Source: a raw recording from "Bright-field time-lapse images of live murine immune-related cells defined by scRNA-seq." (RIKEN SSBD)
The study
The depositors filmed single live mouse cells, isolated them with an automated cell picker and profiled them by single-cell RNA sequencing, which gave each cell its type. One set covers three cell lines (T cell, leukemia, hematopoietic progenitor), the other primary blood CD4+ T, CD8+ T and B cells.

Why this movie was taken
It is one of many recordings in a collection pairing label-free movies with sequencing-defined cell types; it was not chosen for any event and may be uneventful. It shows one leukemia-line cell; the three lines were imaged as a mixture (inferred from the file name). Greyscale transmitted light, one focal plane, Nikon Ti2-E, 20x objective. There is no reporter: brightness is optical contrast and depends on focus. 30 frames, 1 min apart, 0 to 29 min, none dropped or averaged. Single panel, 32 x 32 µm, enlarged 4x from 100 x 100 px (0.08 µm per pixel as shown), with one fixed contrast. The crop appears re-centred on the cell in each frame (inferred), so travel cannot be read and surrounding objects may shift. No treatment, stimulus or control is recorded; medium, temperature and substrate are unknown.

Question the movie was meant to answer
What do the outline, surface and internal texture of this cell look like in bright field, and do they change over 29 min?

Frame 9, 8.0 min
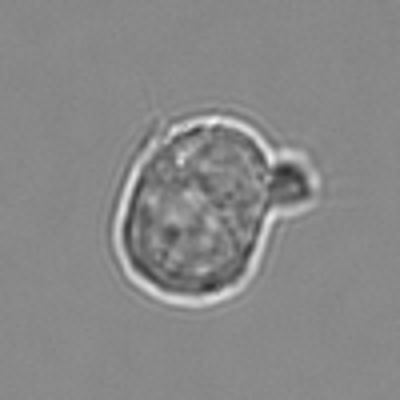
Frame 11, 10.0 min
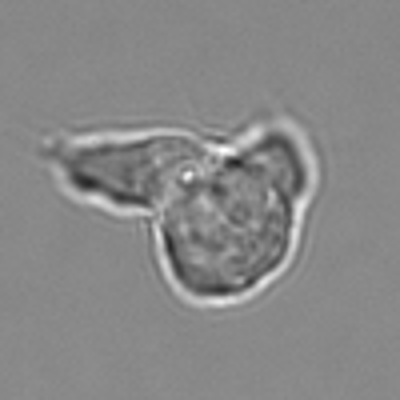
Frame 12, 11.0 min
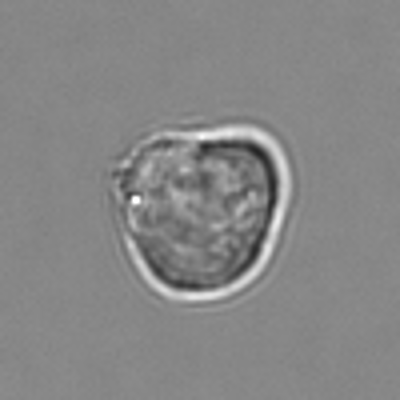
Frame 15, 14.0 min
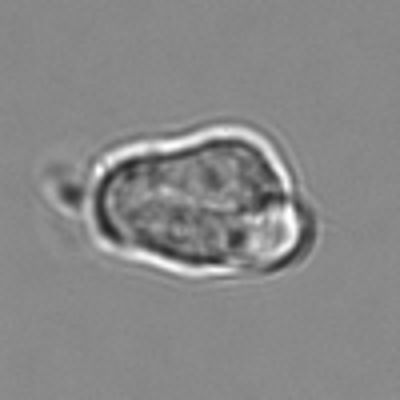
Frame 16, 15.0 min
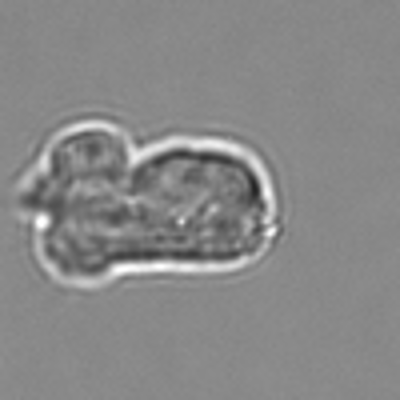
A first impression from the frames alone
The cell extends and collapses in a near-regular rhythm of about 3 min. Seen: the outline is compact or lacks a long front at 8, 11, 14, 18, 21 and 24-25 min. Extended states fall between these, at 9-10, 12-13, 15-17, 19-20 and 22-23 min. Successive compact states are about 3, 3, 4, 3 and 3 min apart. The notes describe each collapse but not the spacing. Established: lymphocytes in tissue often move in lunges and pauses lasting minutes. Inference: a relaxation cycle may operate, in which actin assembly or pressure extends the front, stretch or tension recruits contraction, and the front fails and resets. With one frame per minute and about five cycles, chance or aliasing of a faster cycle is possible. The 14 min state is compact only in lacking a long front; its body is elongated.

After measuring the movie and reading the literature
Cell lunges and rounds up, without proven rhythm
One mouse leukemia cell repeatedly pushes out long bulges and rounds up again within a minute; a three-minute beat is not established, because chance gives the same spacing when a fast-changing shape is photographed once a minute.

The decisive tests, imaging every few seconds with a contraction reporter in many cells, cannot be run here. What follows concerns one cell, with five others for comparison.

The cell extends long, sometimes double processes and a minute later can appear as a smooth, nearly round body. Segmentation confirms this: the excess reach of the outline runs from 1.7 to 15.4 um and changes by more than 4 um in 10 of 29 adjacent frames, and in 5 of 15 pairs once defocused and clipped frames are removed. Focus change, the single plane and the re-centred crop therefore blur the measurement but do not create the shape changes. One-minute sampling, however, could create the apparent beat.

The rhythm is not established. Compact states at 8, 11, 21 and 25 min are genuine and 18 min is moderate. At 14 min the cell is long though smooth, and at 24 min it carries a long process. Minima of reach lie 2.89 min apart; shuffled frames give 3.01 with the same spread. In any sequence with little memory one point in three is a local minimum, so three minutes is the chance value. Whole-movie spectral power at 2.6-4 min is unremarkable for all five features, and a scan over windows and features gives p 0.20.

Evidence on the other side should be stated. Solidity, which reports notches and side processes, peaks at 8, 11, 14 and 18 min, then loses the spacing. In one subset of 19 in-focus frames it is significant (p 0.003, also as best of five features), but four other exclusion rules give best-of-five p of 0.05-0.64. The other four features show nothing in that subset. Simulated cycles with 10% jitter are found in 83-99% of trials but with 30% jitter in only 25-46%. So a tight clock in cell length is unlikely, and a loose or brief one remains possible.

None of five other movies has significant power at 2.6-4 min. The progenitor cell does show small shape changes at 3.8-5 min (AR p <0.0005), and two cells have uncorrected slower peaks near 8 min. One other leukemia cell of three lunges and rounds up clearly.

The best account is irregular amoeboid protrusion and retraction, filmed too slowly. Chronic lymphocytic leukaemia cells change between round and irregular in under 20 s. The strongest rival is a real cycle: human CEM T lymphoblasts elongate and retract with a 3.5-min cAMP period, so even a true rhythm here would be a new case of a published one. Tension and contraction as its cause are untested. The record has no paper text and no paper was found.

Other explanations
1. A real but loose or short-lived ~3-min cycle (about 18%). For: solidity at 8-18 min; human CEM T lymphoblasts elongate and retract every 211.8 +/- 11.7 s (PMC8173256). Against: ext, AR, Feret and area show nothing over the whole movie or in the in-focus subset; the published rhythm was very regular per cell; 0 of 5 other movies show it.
2. A regular faster clock aliased by 1-min sampling (about 6%). For: CLL lymphocytes go between round and irregular within about 20 s (PMC3995717). Untestable here; irregular fast turnover belongs to the main explanation.
3. Focus change or tumbling as the whole cause (about 3%; part contributor likely). For: strong refocusing at 3 and 21-28 min and processes leaving the plane. Against: 5 of 15 in-focus unclipped pairs still change by >4 um.
4. Segmentation or crop error (about 1%): minima hardly move over four thresholds, contours follow the cell.

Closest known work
NEAREST, passages opened: PMC8173256. CEM T lymphoblasts on CXCL12/VCAM-1; some non-migrating cells go through elongation/retraction cycles with a 211.8 s (3.5 min) cAMP period. Same: leukocyte line, round/elongated alternation, period. Differs: human, chemokine-coated, 10-s imaging, reporter, regularity shown. Left as new if true: a mouse leukemia line with no recorded stimulus, which is only a new case.
PMC3995717 (passages opened): chronic lymphocytic leukaemia cells switch round/irregular in <20 s; same shape cycling with no claimed period; human primary B cells, second-scale imaging.
PMC2581918 (passages opened): Dictyostelium shape oscillation of 2.5-3.5 min by autocorrelation; different organism, faster sampling.
PMC9395190 (passages opened): contraction-extension cycles of about 5-11 min in 3D matrix; slower, matrix-embedded.
Not opened, abstract only: PMC2864235 (amoeboid motility as alternating expansion and retraction); PMC4709586 (non-periodic actomyosin droplet oscillation).

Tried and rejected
Autocorrelation, periodogram, band power and minima intervals for ext, AR, Feret, area and solidity, whole movie and 8-26 min; window-and-feature scan and in-focus subset; five exclusion rules by four thresholds. The in-focus solidity result is kept as a hint, not accepted, because it was post hoc and weakens under other rules. Tip direction: lag 1 p 0.22, lag 2 p 0.23, lag 3 p 0.015, lag 4 p 0.09; the lag-3 value is one of four tests and many tips at 12-23 min point the same way, so not accepted as a cycle. A check output was truncated; controls were rerun in a check and the progenitor tests in a check. My first draft called the rhythm 'not real'; a check made that too strong.

